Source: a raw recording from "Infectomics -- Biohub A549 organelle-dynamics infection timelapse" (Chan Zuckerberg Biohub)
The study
Live A549 human lung adenocarcinoma cells carrying fluorescent reporters are filmed over time on Mantis, a combined label-free and light-sheet microscope, to record organelles during flavivirus infection. With this marker, 45 fields received Zika virus at MOI 5 and 9 were uninfected controls. Fields of one well can overlap, so they are not independent replicates.

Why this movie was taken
It is one Zika (MOI 5) field of that collection, not chosen for what it shows. Left: fluorescence, green = SEC61B (endoplasmic reticulum), magenta = pAL17 (viral infection reporter). From general knowledge, not the record, such sensors are anchored in the endoplasmic reticulum and move into the nucleus once cut by the viral protease. Right: label-free phase of the same field, one plane. 57 frames, 30 min apart, 5 to 33 h after infection (taking the archive's 'hours post perturbation' as the first frame); 0.260 µm per pixel. Nine frames are empty in the archive and shown black. Fluorescence is a projection that may not span the full cell depth, at gamma 0.7 and fixed contrast; the brightest parts can saturate. Bleaching, drift and focus are uncorrected.

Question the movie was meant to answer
Do the endoplasmic reticulum marker, the infection reporter and cell shape change over this period, and if so when and in which cells?

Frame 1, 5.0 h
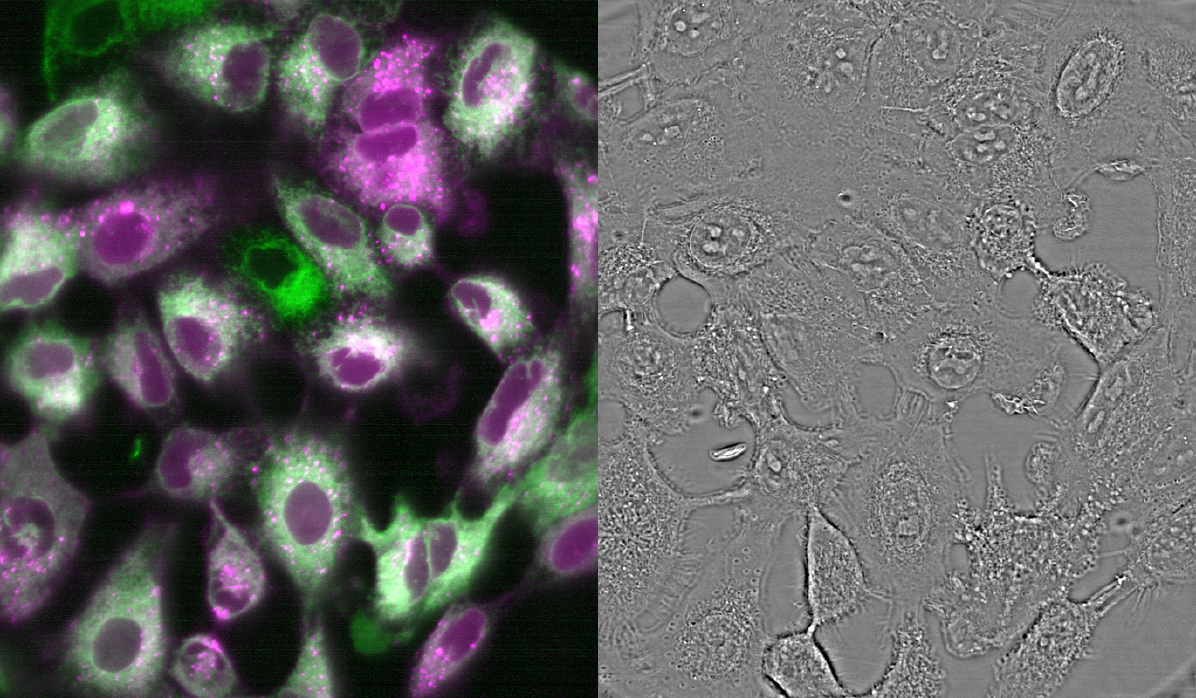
These A549 lung epithelial cells carry SEC61B, a subunit of the ER protein-import channel, so its signal traces the nuclear envelope and the reticular ER spreading from it, normally the site of membrane and secretory protein synthesis. Zika uses this same organelle: in other work, its RNA is translated there into a polyprotein that the viral NS2B-NS3 protease helps cut, and the membrane is remodelled into replication compartments, often packed beside the nucleus. A sensor like pAL17 should be cut by that protease and send its fluorescent part into the nucleus, so the movie can test when each cell makes active protease and whether its ER and shape then change.

At 5 h the cells look largely intact: most are spread and adherent, with clear nuclei and nucleoli in phase, and the ER grades from dense near the nucleus to a lacy periphery. A large cell at the left edge has lost its nucleoli and looks early in mitosis. pAL17 lies over the ER and in bright puncta, perhaps lysosomes or aggregates, and fills many nuclei moderately. Uninfected fields filmed alongside show the same nuclear signal, so it is a baseline; what would report protease is the nucleus overtaking the ER in the same cell. Expression also varies: one central cell has strong SEC61B but almost no pAL17, so it may be unable to report infection. Several nuclei are notched or folded, already at the start.

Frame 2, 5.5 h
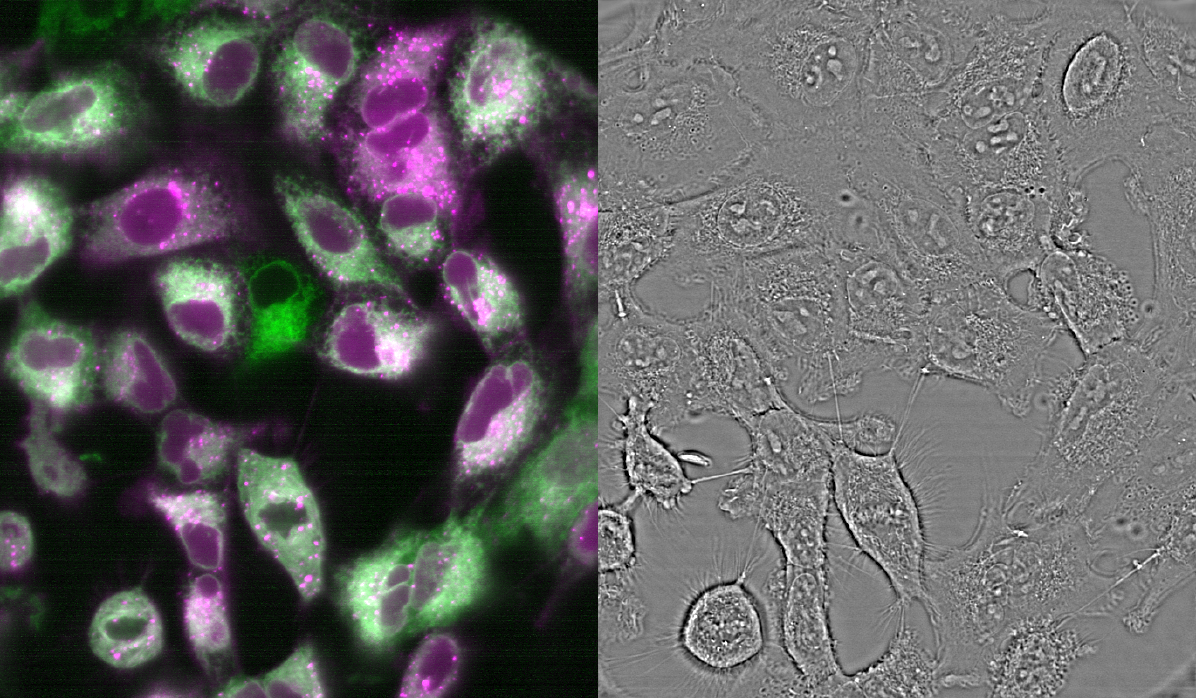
Cells are dividing 5.5 h after virus was added. The lower-centre cell, with an oval nucleus half an hour ago, has lost its nuclear outline. SEC61B and pAL17 now surround a dark central bar that excludes both, most likely condensed chromosomes around prometaphase or metaphase. Its neighbour toward the lower left shows a similar bar and has rounded up, held by fine retraction fibres. The spindle-shaped lower-centre cell has pulled in its margins but has not fully rounded.

When the nuclear envelope breaks down, its membrane normally merges into the ER and soluble nuclear protein spills out, which explains why pAL17 left the chromosome region. This matters for the reporter: loss and later return of nuclear signal around division is not evidence of protease activity. The interphase nuclei show no clear rise in pAL17. At the left edge, the large cell that lacked nucleoli half an hour ago has been replaced by two small contracted cells, most likely its daughters just after division rather than stressed cells.

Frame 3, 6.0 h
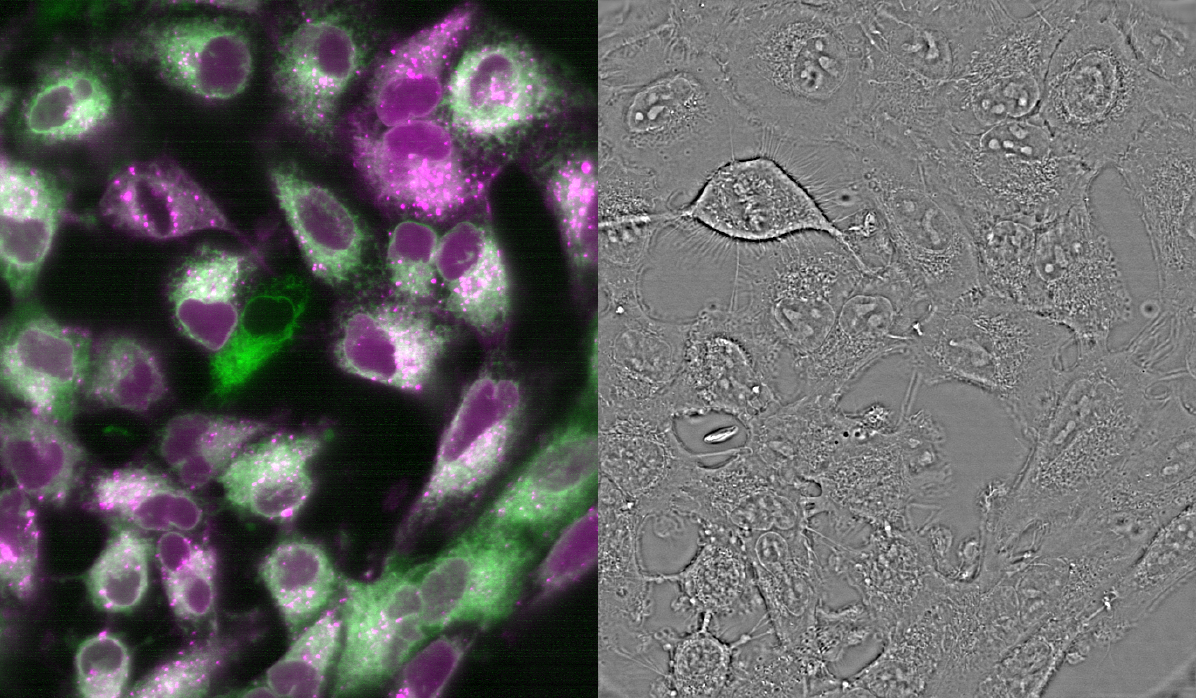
Both cells caught in mitosis at 5.5 h appear to have divided. Where each chromosome bar stood there is now a pair of smaller cells, each with a nucleus rimmed by SEC61B, so ER membrane has rebuilt the envelope within half an hour. The rounded cell and its retraction fibres have given way to flatter daughters. So infection, if established here, has not blocked division.

pAL17 has already returned to the daughter nuclei, though more faintly than in many neighbours. Such rapid return suggests a soluble, import-competent pool inherited from the mother, with import perhaps still incomplete; it need not mean new protease cleavage.

The pAL17-rich cell in the upper left has now entered mitosis: it has pulled in its margins, and its formerly filled nucleus is replaced by a dark bar, probably chromosomes. The contracted left-edge cells have respread, which argues against lasting damage; they may have been finishing division. Interphase nuclei still show no convincing pAL17 rise.

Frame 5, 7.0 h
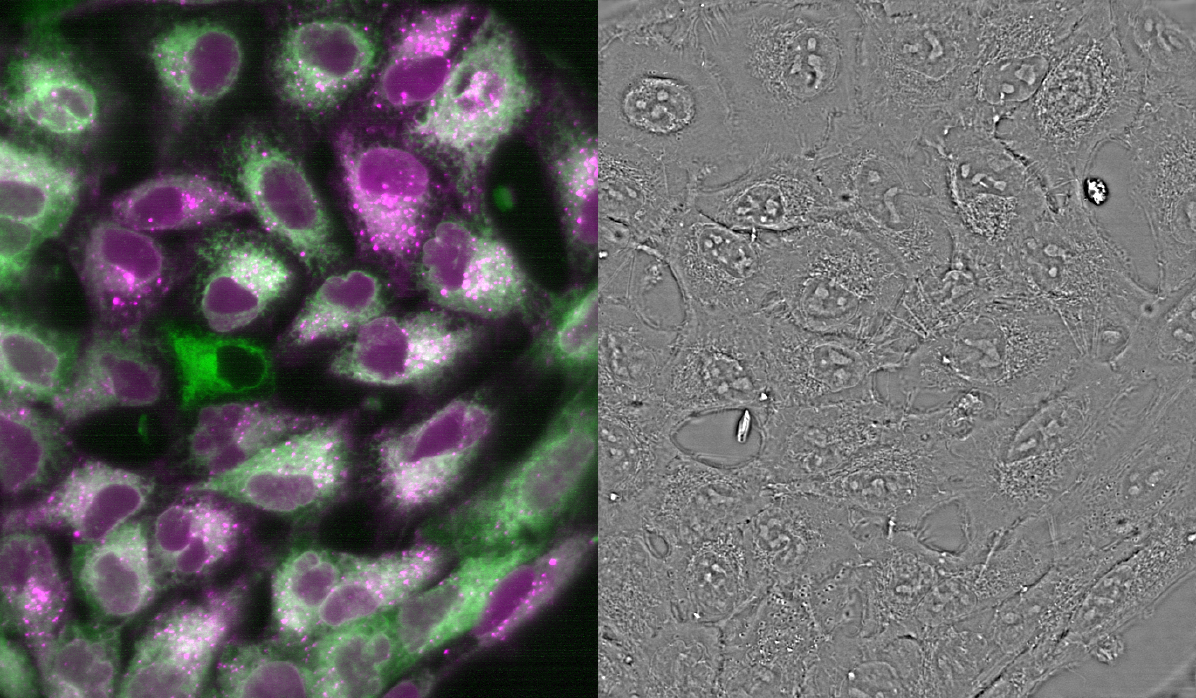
The pAL17-rich cell that was in mitosis at 6 h has completed division. By 6.5 h it had become two small cells, lying on either side of the former chromosome plate and each with a closed nucleus. By 7 h both daughters have flattened, and their nucleoli are visible again in phase. Nuclear reassembly therefore took no more than half an hour, and respreading followed, probably as new adhesions formed.

pAL17 refilled both nuclei by 6.5 h. This repeats the earlier divisions and fits re-import of a pool already present in the mother, so it is not a sign of new cleavage.

The central SEC61B-rich cell has moved away from its neighbour and respread, its dense ER shifting to the other side of the nucleus, as in ordinary migration. Its nucleus stays nearly free of pAL17. Other interphase nuclei show no clear rise, and the ER shows no lasting collapse or new perinuclear mass. Infection remains undemonstrated here, though low protease activity could go undetected.

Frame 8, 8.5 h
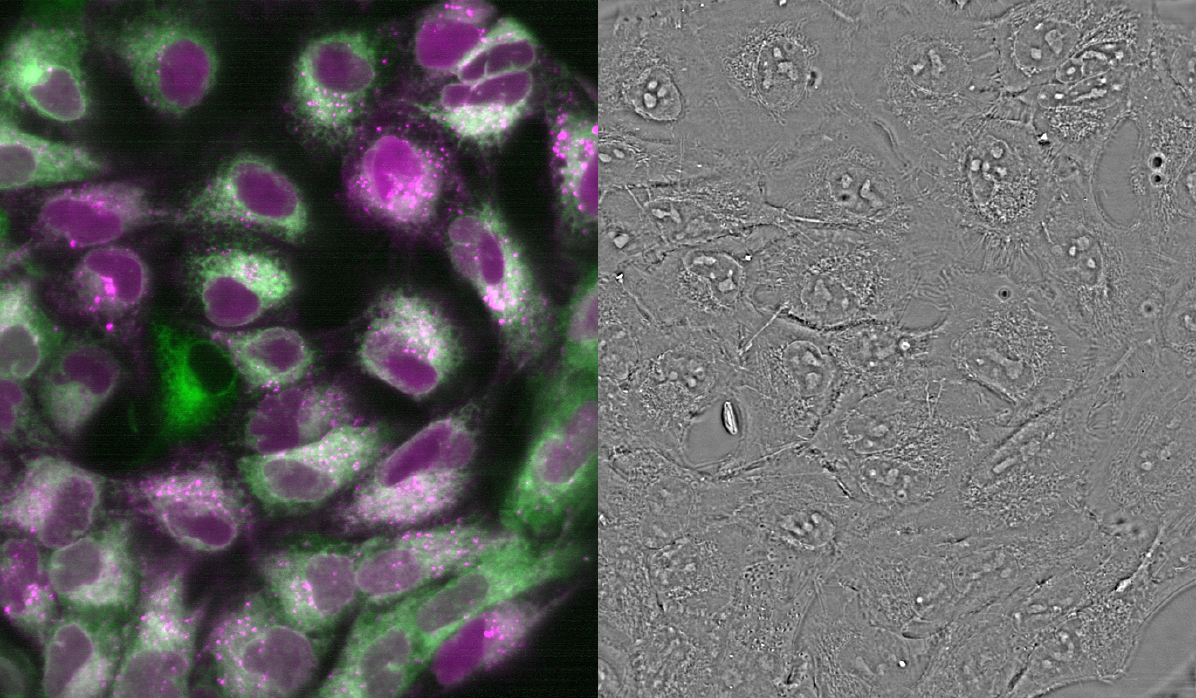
Another cell has completed division, the fifth seen here counting the pair at the left edge. At 7 h the ER-rich cell near the upper right had an irregular, patchy nucleus, possibly early in mitosis. By 7.5 h it had become two rounded, still adjoining daughters, and by 8 h both had flattened, with SEC61B-rimmed nuclei refilled by pAL17. The elongated daughter nuclei now lie side by side, crossed by thin ER-marked lines, probably envelope folds. As in the earlier divisions, this refilling does not indicate protease activity.

The pAL17-rich cell just below has drawn in its tail and become more compact, gathering puncta and ER beside an indented nucleus. Its nucleus looked brighter around 8 h, but a thicker cell would also brighten in projection, so it is a cell to watch rather than evidence of cleavage. The spindle-shaped cell below and right of centre has also rounded its outline, while its nucleus stays closed, which suggests ordinary motility rather than mitosis.

Elsewhere, nuclear pAL17 shows no clear, sustained rise, and the SEC61B-rich cell remains nearly pAL17-free with intact ER.

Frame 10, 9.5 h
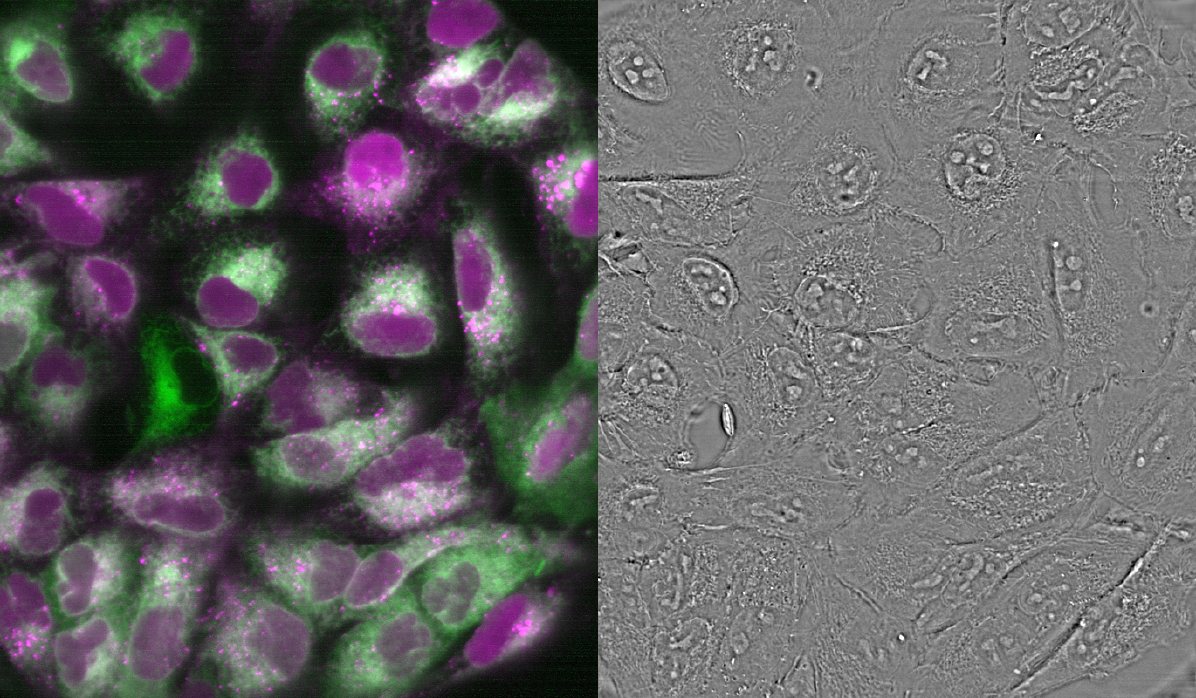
The cells are reshaping their nuclei and redistributing ER, while pAL17 makes its first small shift toward the nucleus. In five tracked cells nuclear pAL17 is slightly brighter than at 8.5 h while the reporter over the ER holds or dims, so the nucleus-to-ER ratio edges up together, for example from about 0.5 to 0.6 in the cell above centre. A single small step could be noise, but thickening alone should not lower the ER signal, so early protease activity is possible.

The cell right of centre has smoothed its folded nucleus into an oval, with ER and puncta gathered on one side; the spindle-shaped cell to its upper right has elongated again. Several nuclei lower in the field have instead become more lobed. Such opposite changes fit varying cytoskeletal forces on nuclei in moving cells better than one common viral effect.

The recent daughters near the upper right now show rounded nuclear compartments separated by SEC61B-lined boundaries, perhaps deep lobes or partitions from imperfect nuclear reassembly. The right-edge cell's puncta look larger, perhaps swollen lysosomes or aggregates. No new mitosis is evident.

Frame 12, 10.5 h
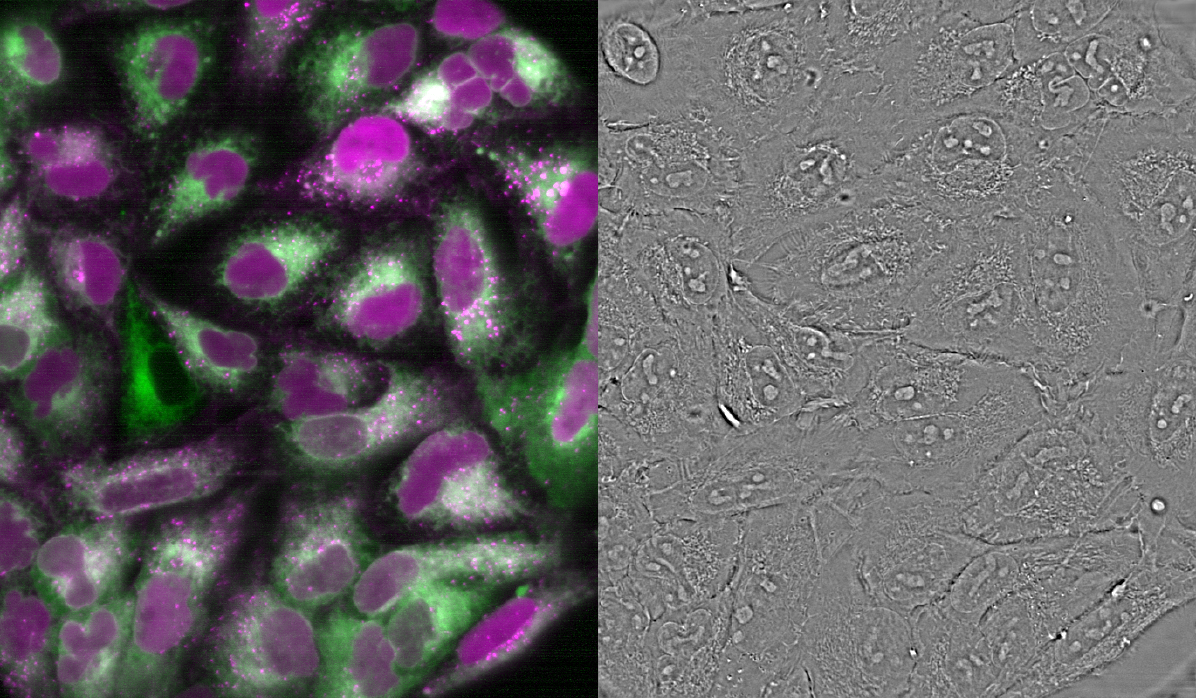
PAL17 is moving from the ER into the nucleus in many cells at once, the first field-wide sign of viral protease activity. Nuclei brighten while the ER around them dims: in the cell right of centre the nucleus rises from about half the ER's reporter level at 8.5 h to roughly equal it, and in the pAL17-rich cell it now exceeds the ER. Opposite changes in two compartments of one cell are not explained by thickness, which would brighten both, and uninfected fields show no such shift. The timing resembles an ER-anchored sensor in dengue infection, where translocation began at about 8 h (PMC9640912). The pale spindle-shaped cell at the centre still keeps most reporter over its ER.

Meanwhile migration and nuclear remodelling go on. The abnormal daughters near the upper right show several rounded, pAL17-filled compartments with SEC61B rims, which favours true lobes or micronuclei over folds. Two nuclei have become indented or lobed, probably under cytoskeletal forces. The SEC61B-rich cell narrows to a point but keeps its nucleus nearly free of pAL17. No new mitosis is evident.

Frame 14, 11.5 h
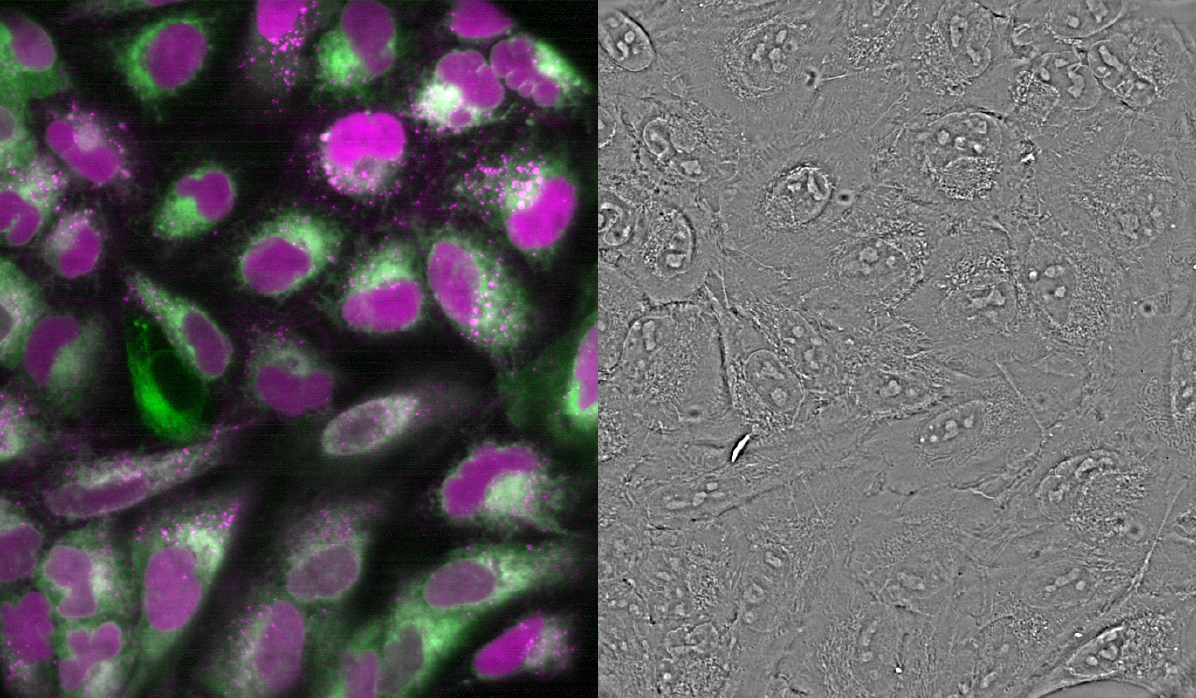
The nuclear shift of pAL17 has passed the balance point: in most tracked cells the nucleus is now brighter than the ER, by about 1.2-fold in the cell above centre and 1.4-fold in the one right of centre, against about half when the shift began. ER signal falls as nuclear signal climbs, as expected if protease releases the sensor from its membrane anchor and the freed part is imported.

At the same time several cells in the upper and central field draw their ER in around the nucleus. The pale spindle-shaped cell at the centre, stretched beside its neighbour at 10.5 h, shortened progressively and separated from it; its reporter still lies mainly over the ER. The pAL17-rich cell became compact again, with puncta and ER gathered in a new nuclear notch.

Below and right of centre, a nucleus curves around a denser, rounder ER mass. Zika replication sites can indent nuclei this way in other work, but this nucleus was already bent, so migration or ordinary organelle crowding may contribute. The abnormal daughters near the upper right have moved apart, each keeping a lobed or fragmented nucleus. The SEC61B-rich cell's nucleus still lacks pAL17.

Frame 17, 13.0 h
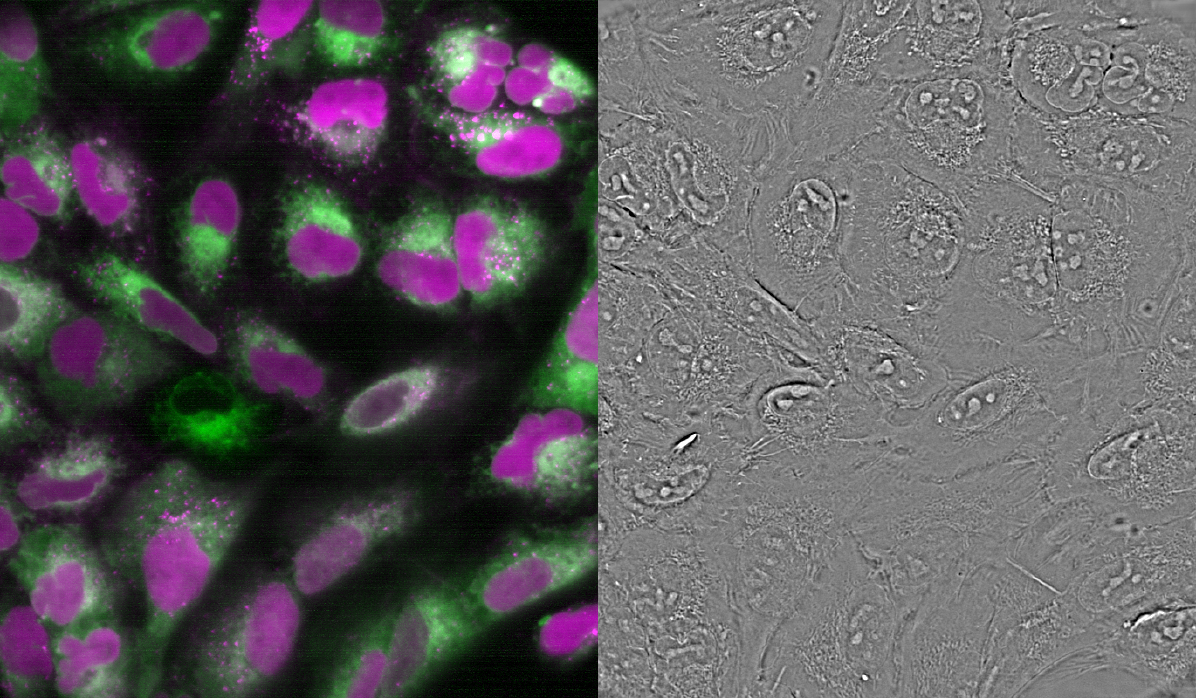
Dense ER is now packed against one side of the nucleus in several cells whose pAL17 has already moved inward. In the cell above centre, the ER cap has become denser, the adjoining nuclear edge has flattened, and nuclear pAL17 is about twice its 8.5 h level and 1.8 times that over its ER. The small cell to its left has compact ER at one nuclear pole and a similar ratio, and the pAL17-rich cell's nucleus is more deeply notched around its ER. Protease activity thus precedes the visible packing in these cells, which makes Zika replication compartments, known to gather ER beside the nucleus (PMC13517270), a likelier cause than migration alone. The pale central cell has shifted neither its reporter nor its ER.

The two cells right of centre have migrated into contact. Their nuclei now lie close to the new boundary, and the right one has narrowed and bent with ER and puncta behind it, probably from cytoskeletal forces.

The SEC61B-rich cell withdrew its point, rounded by 12 h, then respread a lacy ER; its nucleus flattened but still lacks pAL17. The abnormal daughters abut again, so their separation was temporary.

